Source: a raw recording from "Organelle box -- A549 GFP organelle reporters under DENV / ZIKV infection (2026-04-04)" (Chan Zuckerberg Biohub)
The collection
Live A549 human lung adenocarcinoma cells, each well carrying one GFP-tagged organelle marker, were imaged in 3D every 6 hours on a spinning-disk confocal under three conditions: uninfected, dengue virus and Zika virus. For this marker there is one well per condition and nine fields per well.
This movie: one field of well C5, given dengue virus. Left, GFP-tagged RPL36, a marker for ribosomes, in grey; right, label-free phase of the same field, one plane, reconstructed from brightfield. Five frames, at 0, 6, 12, 18 and 24 h after the first frame; filming began a few hours after virus was added, and the dose is not given. Scale 0.352 µm per pixel. GFP is a maximum projection that may not span the whole cell depth, shown at gamma 0.7 with fixed contrast; the brightest parts can saturate. Bleaching, drift and focus are not corrected. No channel reports which cells are infected, and cells can move, divide or detach unseen between frames. Fields of one well may overlap and are not independent replicates. The field was not chosen for what it shows and may be uneventful.

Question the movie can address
What, if anything, changes in the RPL36 signal and in the cells' number, shape and appearance over 24 h in a dengue-exposed well, and does it differ from the uninfected and Zika wells?

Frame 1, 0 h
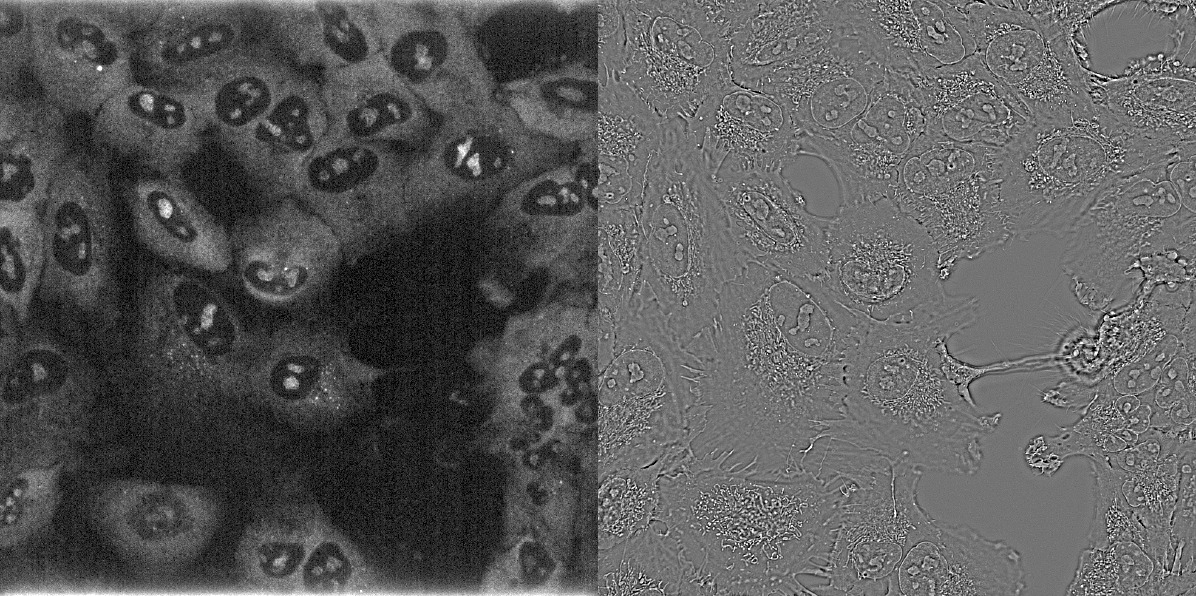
These A549 cells are running a ribosome supply line that RPL36, a large-subunit protein, lets us follow. RPL36 is made in the cytoplasm, imported into the nucleus, built into pre-60S particles in the nucleolus and exported for translation. Most cells show that steady state: RPL36 fills bright nucleoli and a diffuse cytoplasm, while the nucleoplasm stays dark, as expected if little of it lingers there. GFP cannot separate assembled ribosomes from free protein, or report translation rate.

Dengue depends on this machinery. In other work, its RNA is translated at the ER and host translation is often repressed, while capsid protein can enter nucleoli. The movie asks whether nucleolar or cytoplasmic RPL36, or cell survival, changes as infection could proceed.

A few hours after virus addition, most cells are flat and spread, with sharp nuclear outlines in phase, around a cell-free gap. Not all are typical: beside the gap, one cell mass contains many small, clustered nuclear compartments, probably a multinucleated giant cell, and a granular, rounded body is tethered across the gap by a thin strand. One cell lower down has a mottled nucleus with poor exclusion, perhaps nearing mitosis. A few cells carry perinuclear puncta, possibly lysosomes or aggregates. None of these identifies infection.

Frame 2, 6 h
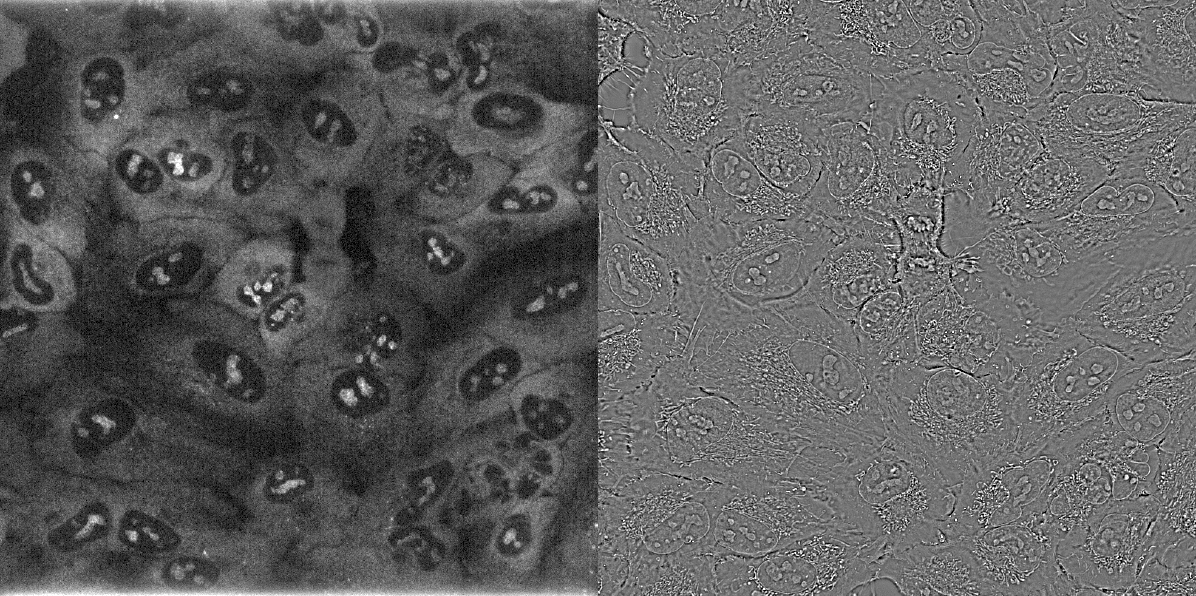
The cells have closed most of the open space, so this dengue-exposed sheet is still spreading and dividing rather than dying. The narrow bridge between the last openings is probably a cell caught in late anaphase or telophase: phase shows two parallel chromosome-like plates about 14 µm apart with the cell pinched between them. RPL36 there is diffuse and nucleolus-free, with a dim bar at each plate, as expected because nucleoli come apart in open mitosis (PMC4032110) and condensed chromatin excludes ribosomes.

RPL36-positive cytoplasm now covers the former gap. Recognizable cells on its two sides probably lie about 15–25 µm closer together, on top of a shared shift of the field, so migration contributed to closure. More nuclei are in view, through division, migration or that shift. The mottled nucleus cannot be followed through it. Another close pair of nuclei, higher up, carries patchy, fragmented RPL36 and may be daughters rebuilding nucleoli after mitosis.

Most cells keep bright nucleoli, dark nucleoplasm and diffuse cytoplasmic RPL36, so there is no field-wide loss of nucleolar RPL36. The clustered compartments, probably the giant cell's, persist at the lower edge, while the tethered body is no longer recognizable. None of this looks dengue-specific; infection may be early, sparse, or not alter RPL36 distribution.

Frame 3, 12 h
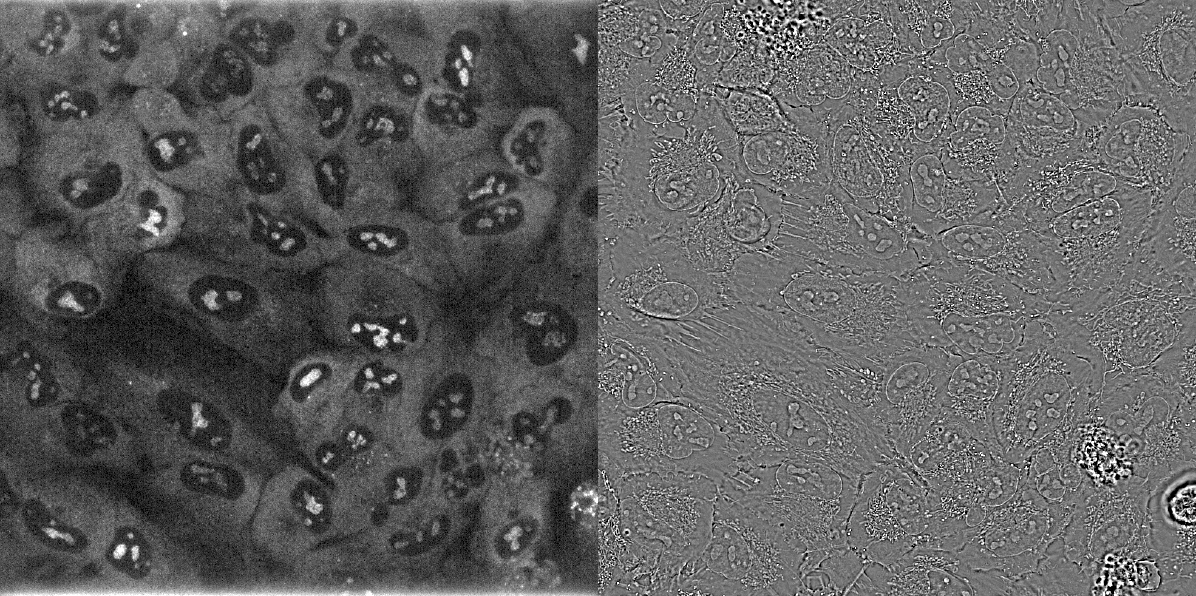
The sheet has become nearly confluent while a few cells are now probably dying. Spread cells with RPL36-positive cytoplasm cover the remaining openings, and nuclei are packed more closely, through division, migration or drift. Three dark, coarsely granular clumps have appeared in phase, along with a rounded body at the edge of the field. The rounded body carries bright RPL36 puncta, and the two lower clumps carry speckled signal, so these are probably shrunken or fragmented cells, or their debris settled on the sheet. One lies beside the clustered nuclear compartments, but its origin was not captured. Turnover in a crowded culture could explain this, but two uninfected fields show almost no such clumps, even once they become confluent. A virus effect is therefore plausible, though unproven for any one cell.

The surviving cells keep bright nucleoli, dark nucleoplasm and diffuse cytoplasmic RPL36, so there is still no field-wide nucleolar disruption. The patchy pair cannot be traced confidently, leaving its post-mitotic interpretation untested. One compact cell has strong nucleolar RPL36 and a round RPL36-poor compartment against its nucleus, perhaps a vacuole or nuclear lobe; this does not establish infection.

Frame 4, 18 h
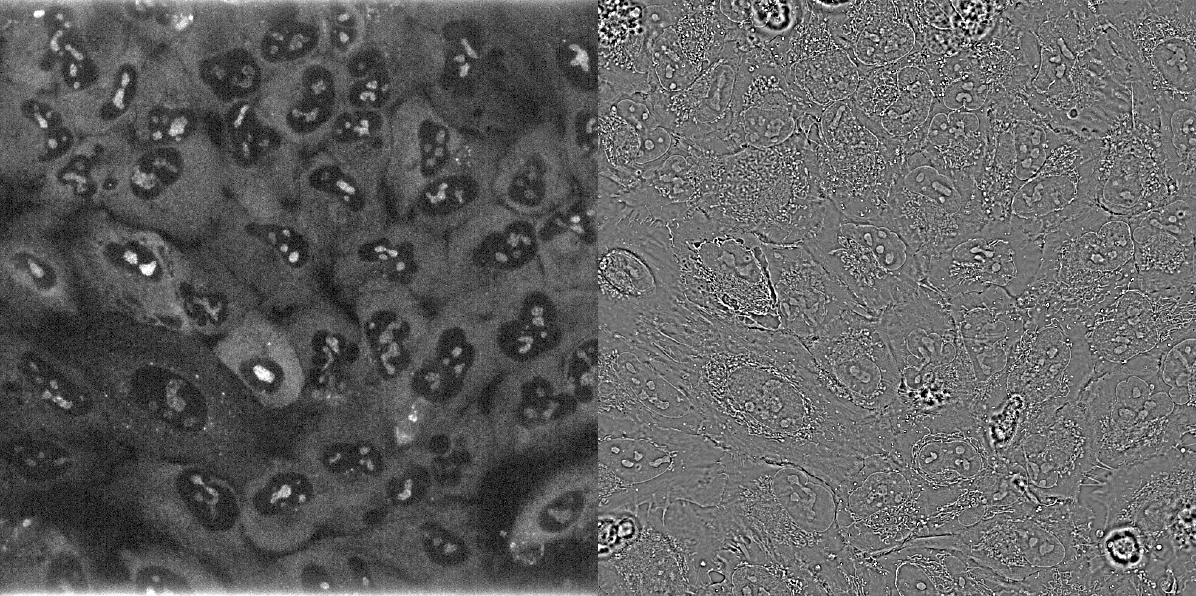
The sheet remains alive and crowded, but more cells have probably died or shed debris onto it: compact, granular or rounded bodies in phase have risen from four at 12 h to about eight, and one near the clustered nuclear compartments carries bright RPL36 speckles. Some could have drifted in, so they do not give a death rate.

One cell toward the left now has a distinctive cytoplasm: RPL36 is patchy and streaked around dark gaps, its nucleoli are bright, and phase shows a granular body bordered by smooth, elongated clefts. Fluid-filled vacuoles or swollen organelles, or retraction from its neighbours, could exclude ribosomes there. In other work, dengue folds ER membrane into replication vesicles, but those are far too small to resolve here, so the gaps do not show that remodelling. It may be the compact cell noted earlier, though tracing is uncertain.

A neighbour with one very bright nucleolus is probably the compact cell already brighter than average at 12 h. It stands out more now, at about twice the field's typical RPL36 level, perhaps because it is thicker or expresses more RPL36. Most cells keep bright nucleoli and dark nucleoplasm, so any change remains cell-by-cell rather than field-wide.

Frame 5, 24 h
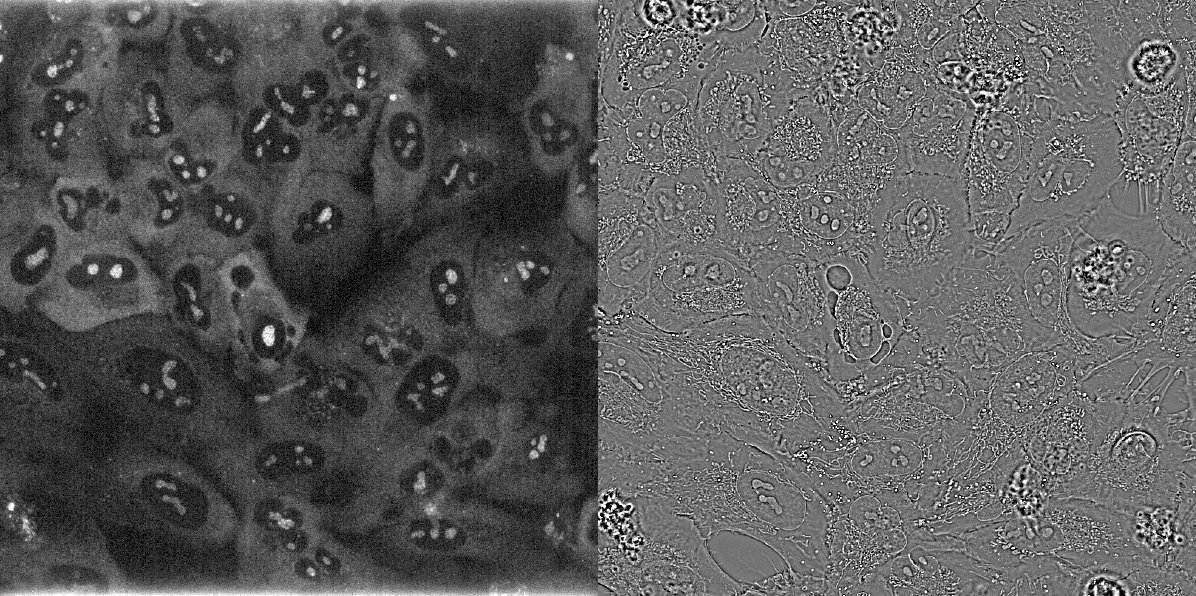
The dengue-exposed sheet is loosening locally, and death or shedding probably continues. Small cell-free openings have appeared, with thin retraction fibres beside them at the right, about ten granular or rounded bodies lie on the cells, and somewhat fewer nuclei are in view. Migration, drift and crowding could contribute, though two uninfected fields are confluent and almost free of such bodies at this time.

The bright compact cell has probably become the one whose RPL36-rich cytoplasm is now interrupted by several round compartments around a granular core. The largest, about 8 µm across, is smooth-edged in phase, poor in RPL36 and ringed by RPL36-rich cytoplasm, so it fits a fluid-filled vacuole better than a surface bleb. Its strong nucleolus persists, so this looks more like cytoplasmic stress than nucleolar loss. Similar vacuolated cells are present at 24 h in another dengue field and two Zika fields, but not in the two uninfected ones. The streaked cell may be the bright, flat neighbour with two round nucleoli and smooth cytoplasm; if so, its gaps were transient.

Cytoplasmic RPL36 is dimmer and more uneven than at 18 h, with broad dim areas, perhaps thin or low-expressing cells. Bleaching alone fits poorly, because the uninfected fields did not dim over the same interval. A few nuclei have faint, fragmented nucleolar signal, but most retain bright nucleoli. By 24 h, this field gives no uniform RPL36 response; attributing damage in any one cell to dengue still needs an infection marker.

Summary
A549 cells make RPL36 in the cytoplasm, import it into the nucleus, build it into pre-60S particles in nucleoli and export these for translation. Bright nucleoli, dark nucleoplasm and diffuse cytoplasmic signal fit that cycle, although GFP does not measure translation or separate free RPL36 from assembled ribosomes.

At 0 h the spread cells bordered a large gap. By 6 h they had covered most of it, partly by moving together, and a cell probably in late anaphase or telophase, its nucleoli dispersed, sat between the last openings. By 12 h the sheet was nearly confluent. Granular clumps and a rounded body, some carrying RPL36 speckles, appeared at 12 h. Such bodies rose from about four at 12 h to about eight at 18 h and ten at 24 h, probably reflecting death or shedding. By 24 h small openings and retraction fibres showed local loosening, and one compact, RPL36-bright cell had probably become vacuolated. Cytoplasmic RPL36 was then dimmer and more uneven than at 18 h, but most surviving cells kept RPL36-rich nucleoli throughout.

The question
Partly answered. RPL36 keeps its basic nucleolar and cytoplasmic pattern in most cells from 0 to 24 h, with no uniform redistribution. Two uninfected, one further dengue and two Zika fields look the same in this respect. In other work dengue represses host translation in A549 cells (PMC5225315), so a stable RPL36 pattern does not exclude it.

What differs is cell damage. Granular or rounded bodies accumulate from 12 to 24 h here and, more weakly or later, in the other dengue and both Zika fields: in phase, strong-contrast clumps cover 5.5–7.8% of each virus-exposed field at 24 h but only about 0.1% of the uninfected fields. Vacuolated cells appear at 24 h in all four virus-exposed fields and neither uninfected one. This fits a virus effect shared by dengue and Zika, and Zika-infected A549 cells begin rounding around 24 h after infection in other work (PMC9431523). It does not distinguish the two viruses. The uninfected fields began sparser, although they reached confluence by 24 h; infected cells are unmarked, fields of a well are not independent, and one well per condition cannot separate virus from well-to-well variation. The dimmer cytoplasm at 24 h is not explained by bleaching alone, since uninfected fields did not dim, but could reflect cell thickness or expression.

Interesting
1. A group of cells, or probably one multinucleated giant cell, contains clustered nuclear compartments at 0 h; a similar cluster remains recognizable through 24 h. It may have arisen by failed division or fusion. Its presence in the first frame makes a late viral effect unlikely. Membrane and DNA labels with frequent imaging would test this.

2. Several nuclei at 18 and 24 h look lobed or have small RPL36-poor compartments beside them. These may be micronuclei from faulty mitosis, but vacuoles would look similar. Some nuclei in an uninfected field are also lobed, so this need not be viral; confidence is low. DNA and lamin stains, with blinded counts across conditions, would distinguish them.

3. A compact cell with bright RPL36, probably present from 12 h, became the vacuolated cell at 24 h, still with a strong nucleolus. Similar cells in other dengue and Zika fields, with clear pockets around a granular core, suggest a common stress or death route in which cytoplasmic swelling precedes nucleolar failure. Zika induces paraptosis-like vacuoles in neural progenitors (PMC9555206), but whether this is the same is a guess. A streaked neighbour at 18 h may have recovered by 24 h, so swelling might be reversible. Imaging every few minutes with ER, lysosome and death markers, then staining for dengue NS3 or double-stranded RNA, would test this.

